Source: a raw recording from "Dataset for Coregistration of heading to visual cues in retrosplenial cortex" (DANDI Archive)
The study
The authors image calcium activity in retrosplenial cortex of awake head-fixed mice inside an air-floated circular chamber with visual cues on its wall. A motor turns the chamber and the mouse walks along with the floor, so heading relative to the cues changes while the head stays still. The study asks how this region aligns the sense of heading with visual landmarks.

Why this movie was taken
It is one of many recordings, not chosen for what it shows. Male mouse SKKS100 (Slc17a7-Cre, TITL-GCaMP6s); session labelled 'light fade', but whether lights were on in this clip is not recorded. One greyscale two-photon panel (920 nm) shows excitatory cell bodies and neuropil with GCaMP6s, brighter when a neuron fires. Chamber still 0-3.8 s (heading about -44°), then turning at about 20°/s to the end; full turns completed at 21.9 and 39.7 s. The clip is an excerpt (raw frames 3708-4247 of 10050): 180 frames over 53.7 s, about 0.3 s each, three raw frames averaged, binned 2x2, lightly smoothed, fixed contrast. Pixels 1.82 µm (field about 690 µm). Motion and bleaching not corrected; view may be rotated or mirrored.

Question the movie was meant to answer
Does activity of individual neurons or neuropil change with chamber movement or heading, and if so, which cells, when, and does it repeat across turns?

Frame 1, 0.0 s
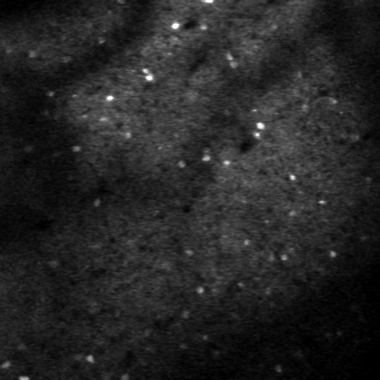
The excitatory neurons of retrosplenial cortex sit where visual input meets the head-direction signal carried from the anterior thalamus, and other work suggests that they help anchor the sense of heading to landmarks. Each neuron here makes GCaMP6s: spikes open voltage-gated calcium channels, calcium binds the sensor, and fluorescence rises within a few hundred milliseconds, then fades over a second or more. A cell's signal therefore reports its recent firing, while the haze between cell bodies pools dendrites and axons, possibly including axons from excitatory cells elsewhere in cortex.

Turning the chamber will change heading relative to the cues while the head stays fixed, so the vestibular organs give little rotation signal. Vision, walking and touch must supply most of it. A heading-tuned cell should fire at one angle and again on the next turn; a movement-driven cell should change when rotation starts.

The chamber is now still, near -44°. A few dozen somata stand out from the neuropil, and only about ten are very bright, including two close pairs, which fits sparse firing. One frame cannot separate recent spiking from high resting calcium or strong expression. Broad dark bands are probably shadows of surface vessels, so dimness there need not mean silence.

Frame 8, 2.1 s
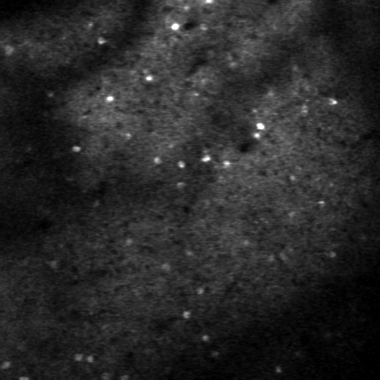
With the chamber still, individual neurons switch in and out of activity while heading stays near -44°, so these changes cannot be heading or rotation responses. They probably reflect ongoing cortical drive or small movements of the mouse, which are not recorded here.

One neuron in the central row of somata, barely visible at first, lights up by 0.6 s and stays bright. Its neighbour brightens more gradually, and a third cell just below them appears at about 1.8 s. Meanwhile the bright soma farther along, one member of a close pair, and a second, dimmer pair all fade over one to two seconds, as expected when firing stops and GCaMP6s releases calcium. Because the faded cell's partner stays bright, a focus shift is an unlikely cause.

Several of the brightest somata hold steady, through sustained firing or high resting fluorescence. The neuropil wanders upward by 3-9%, so pooled input also varies without any turning. This turnover is the baseline against which rotation responses must be judged.

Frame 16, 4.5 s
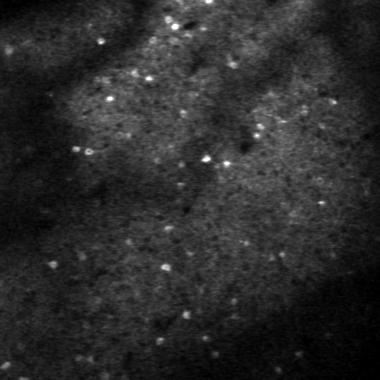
As the chamber begins to turn, the whole field of retrosplenial cortex becomes more active together. Neuropil fluorescence at 4.5 s is about 11% above its average while the chamber was still, and the rise is similar in the upper, lower and right parts of the field. It is larger where the tissue itself is brighter, as a change in indicator signal would be, and stray light would not. Walking, visual flow or arousal could each supply such a shared drive.

New somata join with it. Two were slightly ahead: the cell beside the bright soma near the top edge climbs from about 3.0 s and one in the lower half lights at 3.6 s, both before recorded motion at 3.9 s, so rotation need not have triggered them. A partner to a steady bright soma follows by 3.9-4.2 s, and several cells jump together at 4.5 s. One is a ring: GCaMP6s is largely excluded from the nucleus, so calcium brightens only the cytoplasm around it. Unchanged bright neighbours make a large focus shift unlikely.

Turnover also continued before motion, with one cell rising by 2.4 s and two in the central row already fading by 3.0 s. Heading has moved under about 15°, so a movement-linked or arousal response is more likely than a new preferred heading, though sharp tuning remains possible.

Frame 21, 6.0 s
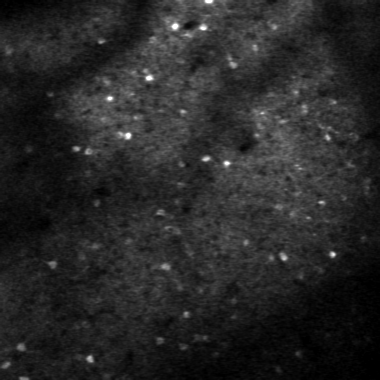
The shared rise in retrosplenial activity peaks and subsides as heading goes from about 15° to 45° past its start. Neuropil reaches about 15% above its still level at 4.8 s, roughly 0.9 s after rotation begins, and is back to that level by 6.0 s although turning continues. Between 4.2 and 4.8 s nineteen of 110 followed somata brighten clearly and only four dim. A shared input at rotation onset, such as walking, visual flow or arousal, fits this better than many cells reaching preferred headings together. In visual cortex, too, neuropil fluctuations are coherent over at least 200 µm [PMC5519560].

Many recruits fade with it. The soma beside the bright cell near the top edge has lost half its signal by 5.4 s, and the pair beside the small dark vessel profile and the ring-shaped cell also decline. Fine neurites stand out at 4.5-5.1 s, when neuropil is highest, so they are probably dendrites or axons carrying the same activity.

Another group comes later. A neuron toward the lower flank and its neighbour are bright by 5.4 s, and another near the top by 5.7 s, while neuropil is already falling. These could be heading responses or spontaneous turnover; only later turns can tell.

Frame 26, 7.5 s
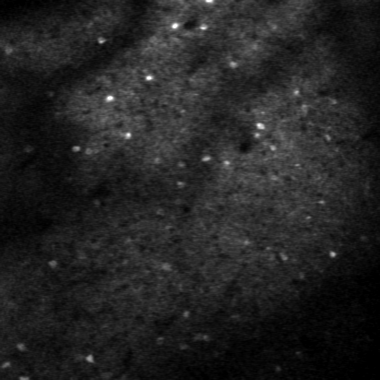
A compact group of three neurons beside the small vessel profile in the right-central field becomes active together as heading passes roughly 60° to 70° from its start. Two of them are the pair that was brightest while the chamber was still and had faded by 6.6 s. The upper member relights abruptly by 7.2 s and the lower strengthens, while a third, silent until now, emerges nearby. Bursts of spikes loading calcium faster than it is cleared would look like this. Because the pair also fired at the starting heading without turning, neither narrow heading tuning nor rotation alone explains it; shared local input or recurring spontaneous bursts fit better.

Other neurons wane: the lower-flank cell that lit around 5.4 s fades from about 6.3 s, and the brighter cell of the central pair dims after 6.9 s, as calcium clears from cells that have probably slowed or stopped firing. These opposite changes argue against a common brightness shift. The fine neurites also fade, following the neuropil down. If the trio nevertheless carries heading, it should fire again near 25 and 43 s.

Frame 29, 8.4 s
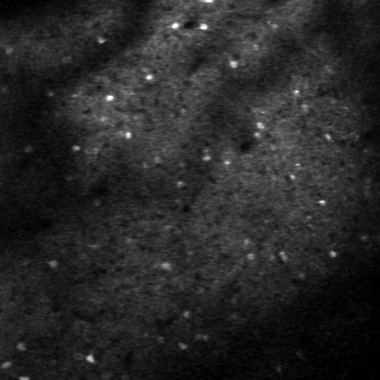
The trio beside the small vessel profile splits up as heading moves from about 75° to 90° past its start, so its members do not share one sustained response. The third, lower-flank neuron has lost more than half its signal by 8.4 s, as if it fired only briefly. The other two stay bright, the upper one dimming somewhat by 8.4 s.

Other neurons take over. One below the trio emerges at 8.1 s, a small one farther toward the flank brightens in step, and a cell in the lower-central cluster comes up from near nothing. The soma across the dark band, dimmer at 7.8 s, also recovers. Neuropil rises with them, by about 11% between 7.5 and 8.4 s, so part of this recruitment is probably a shared fluctuation in input and not a sequence of preferred headings. The small flank cell supports that caution, since it was equally bright at 2.4 s with the chamber still. A slight focus shift could add to the change. The newcomers, if heading-tuned, should return near 26 and 44 s.

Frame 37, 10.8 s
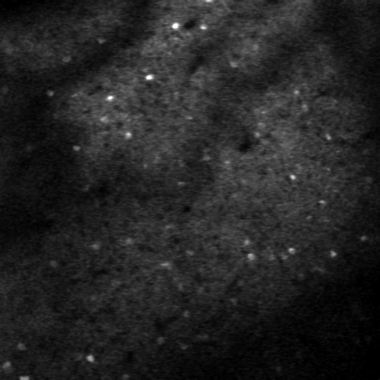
Activity beside the small vessel profile subsides while a few neurons take over, as heading moves from about 90° to 140° past its start. In the two cells still active from the trio, the upper one loses most of its signal by 9.3 s and the lower declines more slowly, becoming faint by 10.5 s. Their firing probably stopped at different times, leaving GCaMP6s to decay. The soma across the dark band and the central pair fade as well.

Against this trend, a neuron below the trio wavers until 9.6 s, then stays bright from 9.9 s. Another emerges at about 9.9 s among the lower-flank cells and is clear by 10.5 s, while a nearby neuron strengthens. These probably reflect new bursts, and heading tuning predicts their return near 28 and 46 s.

Because many scattered cells dim without a matching loss of neuropil signal, a general bleaching explanation is unlikely. A small focus shift could contribute, since vessel edges alter slightly, but it would not easily explain the staggered rises and falls.

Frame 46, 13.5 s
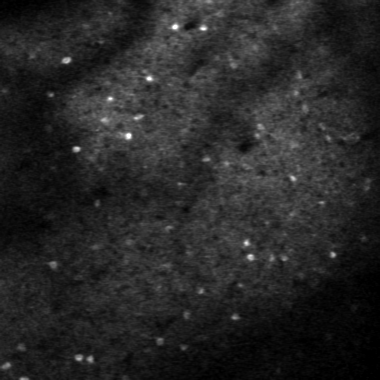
A fresh set of neurons joins the active population as heading moves from about 140° to 195° past its start. A cell across the upper dark band begins to rise by 11.7 s and becomes a clear ring by 12.6 s, its calcium-loaded cytoplasm surrounding the nucleus. It stays bright, as does a neuron near the lower edge that lights beside an active neighbour by 11.7 s. Two cells in the lower half follow around 12.6-13.2 s, and an elongated cell in the upper cluster rises from 12.6 s. Nearby somata strengthen, while a lower-flank neuron fades after 12.0 s, probably because its firing slowed.

The gradual, staggered rises suggest sustained firing rather than one shared burst. Fine neurites near the flank also emerge around 12.6 s; they may carry calcium signals, although the tissue shifts slightly and focus could contribute. If heading drives the ring-shaped cell and the lower-edge cell, both should rise again near 30 and 47 s; spontaneous turnover predicts no such timing.

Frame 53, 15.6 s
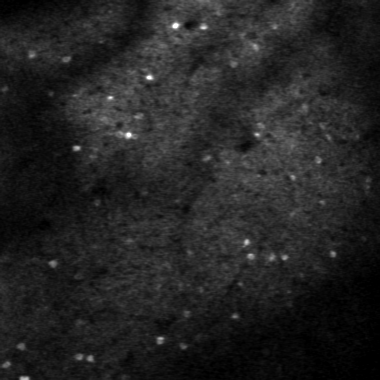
Activity passes to another set of neurons as heading moves from about 195° to 235° past its start. A flank-side neuron to the right of the small vessel profile appears at 13.8 s, peaks around 14.1-14.4 s and is fading by 15.0 s. This fast rise and slower decay fit a brief spike burst followed by calcium clearance from GCaMP6s. A soma at the edge of the vessel profile brightens by 15.0 s, as does one in the lower half, while another across the upper dark band has been visible since 13.8 s.

Meanwhile, the ring-shaped cell there dims, as do the elongated upper cell and a right-central neuron, so their activity did not persist throughout rotation. The flank neurites also fade after 14.4 s; slight tissue movement makes a focus contribution possible.

Steady bright neighbours and little neuropil change argue against one global modulation. Heading tuning predicts that the brief flank neuron fires again near 32 and 50 s; spontaneous bursts need not.

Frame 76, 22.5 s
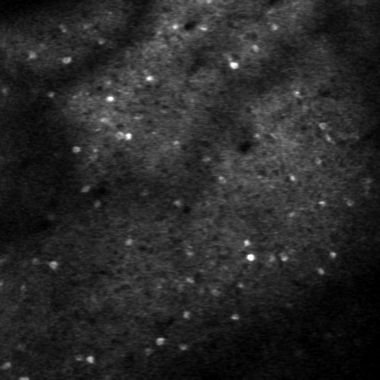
Different neurons pass through sustained and shorter active periods as the chamber completes its first turn at 21.9 s. In the lower-central cluster, the soma below a steadier neighbour is dim at 16.8 s, bright by 18.0 s and still bright at 22.5 s. That spans about 90° of heading, so it suggests prolonged firing or broad tuning, not a single burst. A right-central neuron instead peaks near 19.2 s and then partly fades, as if its firing slowed and calcium cleared. A lower-flank cell emerges by 19.2 s, strengthens by 20.1 s and persists, while the vessel-edge soma wanes.

The turn ends with a second shared recruitment. Neuropil is about 6% below its median at 21.6 s and about 6% above it at 22.5 s, while a neuron in the upper cluster brightens sharply, both cells across the upper dark band rise and many smaller somata emerge. Heading now matches that at about 4.5 s, when the whole field also rose, but this time rotation has not just begun. A view near the starting heading could drive both, or a fluctuation in arousal or walking could coincide with it. The cells recruited are largely different ones, which weakens a heading explanation.

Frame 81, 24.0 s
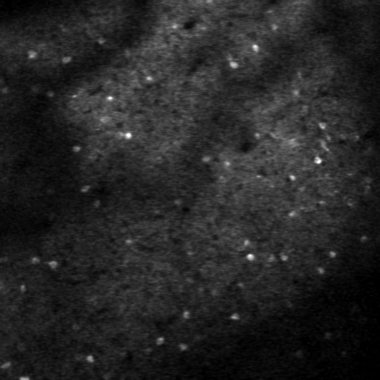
As heading passes about 10° to 40° beyond the start of the second turn, retrosplenial cortex does not repeat what it did there on the first. Fine neurites beside the small vessel profile and toward the flank stand out from 22.8-23.1 s, but they are not the processes that appeared at 4.5-5.1 s: those stay dark, and the new ones lie elsewhere and were invisible then. A flank neuron is faint at 22.5 s and bright by 23.4 s; it is the cell that fired briefly near 14 s, about 170° away in heading. The neuron strengthening near the top is also not the one recruited at 5.7 s. Reuse of other cells at a similar heading points to changing network state more than to a fixed heading code.

Meanwhile its bright upper neighbour and one member of the central pair fade, probably as firing slows. Many small somata seen at 22.5 s dim together while neuropil slides back by about 6%, as a shared drive subsiding would produce, though a slight focus shift could contribute. The third pass, near 41 s, offers a further test of whether the field as a whole prefers this heading.

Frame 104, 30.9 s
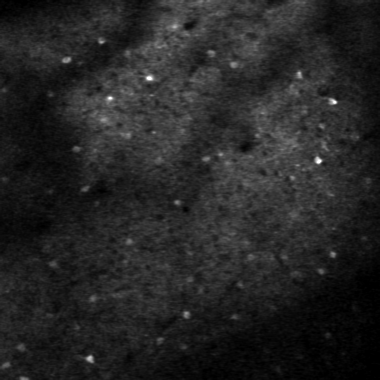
Retrosplenial cortex gives a weak hint of heading-linked activity as the second turn runs from about 40° to 180°. Across the upper dark band the same soma that formed a ring at 12.6 s brightens again by 28.8 s, near 140°, whereas on the first turn it rose at about 155-175°. It was also bright at 22.5 s, near 15°, so one heading does not account for its firing. A different cell, nearer the bank of the dark band, lights by 30.6-30.9 s; it had been bright from 2.4 to 8 s. The lower-edge neuron that lit beside an active neighbour on the first turn stays dark, and the elongated upper-cluster cell does not return.

At 28.8 s a soma beside the small vessel profile, silent until now, fires abruptly. A bright flank neuron and one in the lower-central field light at about the same time, and each then follows its own course.

Other predictions also fail. No compact trio is evident near 25 s. The flank neuron dims by 27.6 s and is bright again from 28.8 s, so its firing is not confined to one heading. A right-central neuron stays active from 26.4 to 28.5 s, then fades as calcium clears.

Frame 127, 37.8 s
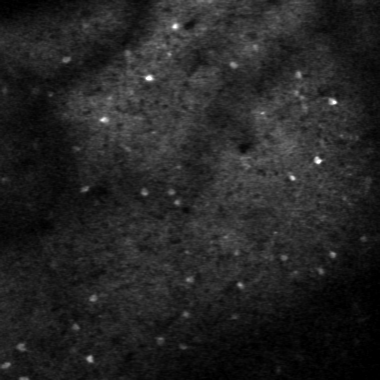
Retrosplenial neurons continue to change one by one as heading moves from about 180° to 320° in the second turn. Across the upper dark band the ring-forming soma does not switch off; it stays visible to 37.8 s. The cell that fades by 32.1-32.4 s is the one nearer the bank. The outermost of the three lights from 31.5 s, peaks at 32.4 s near 213° and fades by 35.4 s, and it also peaked at about 210-230° on the first turn. That makes it the best match across turns so far, but it was just as bright at 23-25 s, near 25-65°, so it is not tuned to one heading. Retrosplenial cells with two preferred directions are known in rats in two-compartment spaces [PMC6055052]; two passes cannot show that here.

Fine neurites beside the vessel profile and toward the flank stand out at 32.1 s and then fade, but focus could contribute. An upper-flank neuron brightens by 30.9-32.1 s and wanes only by 37.8 s. A right-central neuron is bright at 34.2 s, dims by 36.6 s and recovers by 37.8 s, suggesting separate bursts. The bright soma near the top edge, dim since about 23 s, comes back at 37.5 s.

In the upper cluster, one soma fades while its lower neighbour rises and stays bright from 35.4 s. Such opposite changes point to cell-specific firing, not shared arousal.

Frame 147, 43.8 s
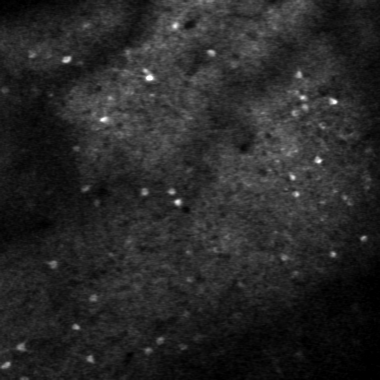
Retrosplenial neurons mostly fail the test of heading coding as the second turn ends and the third reaches about 80°. The shared rise seen at this heading on the first and second passes is absent: neuropil falls about 5% between 40.2 and 41.4 s and few cells join. The starting view therefore does not reliably drive the field.

The upper partner of a steady bright soma is active by 38.7-39.0 s, strongest at 40.5-41.7 s and dimmer by 43.8 s. This cell was bright at 0 s at the same heading, but it stayed dim at the end of the first turn, and the cells that lit near 4.2 and 22.5 s are different ones. The trio's 43 s test fails, since all three of its cells are near neuropil level. Two other right-central neurons are active by 42.9 s, and a compact flank group, one of them silent for most of the clip until now, appears by 43.8 s. Flank neurites do not stand out clearly at 40.8-41.7 s, so they do not follow heading.

Elsewhere, an upper-central soma fades as its neighbour rises from 39.9 s, and several lower-half cells dim while a lower-left neuron emerges. These opposing changes indicate cell-specific firing more than shared arousal.

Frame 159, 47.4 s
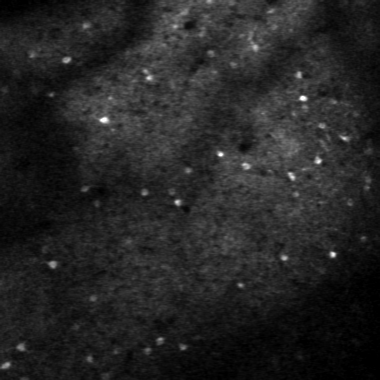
Retrosplenial neurons hand activity on rapidly as heading runs from about 80° to 155° in the third turn, with bursts differing from cell to cell. A lower right-central soma jumps to high brightness by 44.4 s, then fades after 45.6 s, as expected of a spike burst followed by slower calcium clearance. A flank neuron with a short bright process also lights by 44.4 s but stays visible, while a bright soma above it fades.

Two neurons beside the small vessel profile follow, and they are now the strongest candidates for a heading or landmark response. The farther one fires abruptly at 46.8 s, near 145°, having last done so at 28.8 s, near 142°, though it was silent there on the first turn. The nearer one, bright at 47.1-47.4 s near 155°, was also active around 175-180° on the first turn and rose weakly at 28.8 s.

The 47 s prediction is otherwise not met. The first-turn ring cell has been steadily bright since about 38.7 s, so it signals nothing new here. The soma that brightens across the upper dark band is a fourth cell, rising from about 44 s, while the outermost one rises modestly. The lower-edge neuron of the first turn stays dark. Flank neurites emerge again by 46.8 s, though focus could explain this. Steady neighbours argue against global arousal.

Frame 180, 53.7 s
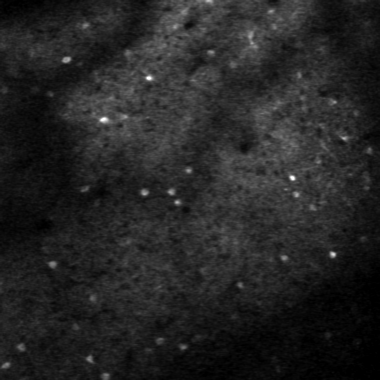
Retrosplenial neurons that were active early in the third turn fall quiet as heading runs from about 155° to 250°, and a smaller set replaces them. Of the two neurons beside the small vessel profile, the nearer one is nearly gone by 49.5 s and the other by 51.6 s. The bright upper-flank cell fades more slowly, to about a third of its peak by the end. These different time courses suggest that firing stopped separately in each cell before GCaMP6s cleared.

Meanwhile a cell in the central row strengthens until about 51 s and stays active, an upper-central soma peaks at about 50.4-51.6 s, and in a touching right-central pair one member fades while the other brightens. A branched bright profile in the upper neuropil, first seen at 47.4 s, is still there at 53.7 s; it is probably a dendrite or another process of one neuron.

Across the upper dark band the ring-forming soma stays bright to the end, although it had dimmed at these headings on the first turn. The outermost soma fades by 48.6 s and rises only weakly near 50.4 s, about 215°, where it was stronger on earlier turns. The brief flank burst expected near 50 s is not evident. Rotation alone does not explain this turnover, and heading or landmark tuning remains a possibility for a few cells only.

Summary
Retrosplenial cortex combines visual landmarks with head-direction input. Its excitatory neurons report recent firing here through GCaMP6s, which brightens soon after spikes and fades over a second or more. Only a few dozen somata stood out at any time, and membership changed throughout, including while the chamber was still (0-3.8 s). The clearest field-wide event followed rotation onset. Neuropil rose everywhere to about 15% above its still level, peaking at 4.8 s, and many somata brightened with it. It was over by 6.0 s although turning continued. A smaller shared rise came at 21.6-22.8 s. Otherwise cells came and went separately. A right-central pair, bright while the chamber was still, relit with a third cell near 7.2 s and then fell silent for the later turns; a lower-central cell stayed active from 18.0 to 22.5 s and beyond; a flank cell fired near 14 s, again from 23 s, and from 28.8 s for most of the remainder. Opposite changes in neighbours point to cell-specific firing for most of the clip, with shared drive at those two moments.

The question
The movie answers it partly. Movement: neuropil and many somata respond to the start of rotation but not to rotation as such. This clip has one onset, but in three of five other recordings, one from the same mouse, neuropil peaked at 4.5-4.8 s, 15-22% above its still level; in the other two it did not. Walking, arousal and visual flow cannot be separated, and two somata began to rise before recorded motion. Heading: there is little evidence that activity repeats. Among 110 somata, 14 looked similar across turns at a level where turn-shifted traces gave 8 to 20, although the same test caught every simulated heading-tuned cell. Neuropil did not repeat either: it rose near the starting heading on the first and second passes but not the third. The best single candidates are two cells beside the small vessel profile. One fired at 28.8 and 46.8 s, within about 5° of the same heading, but was silent on the first turn; the other fired near 12.6 and 47.1 s and weakly at 28.8 s. The upper-band somata are weaker: the ring-forming cell was also bright at 22.5 s and stayed bright from 38.7 s, and the outermost cell peaked near 210° on two turns but also near 25-65°. With under three turns and possible changes in light, weak tuning cannot be excluded.

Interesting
1. The active population drifts over tens of seconds. Of 63 somata that were bright early or late, 19 lost more than two thirds of their signal between the first 12 s and the last 12 s and 21 gained as strongly. The bright soma near the top edge dims from about 21 s, recovers at 37.5-42 s and dims again, so its change is not one-way. Slow changes in excitability or behavioural state could explain this. Confidence is moderate, because the neuropil texture also changes gradually and slow focus drift remains possible. Volumetric imaging with a calcium-independent second label, plus pupil and running records, would test it.

2. Touching neurons behave independently. In the upper-left pair one member fades within the first two seconds, stays mostly dim, and is bright again at 39-43.5 s, while its partner remains visible throughout. This suggests that close neighbours need not share inputs or tuning. I am fairly sure of the difference but not its cause; pairwise correlations against distance would test it.

3. A branched bright profile stands out in the upper neuropil from 47.4 s to the end, where nothing was visible before. It could be a dendritic calcium event or a neuron's process entering focus. Confidence is low; faster, high-magnification imaging with a structural label would distinguish these.

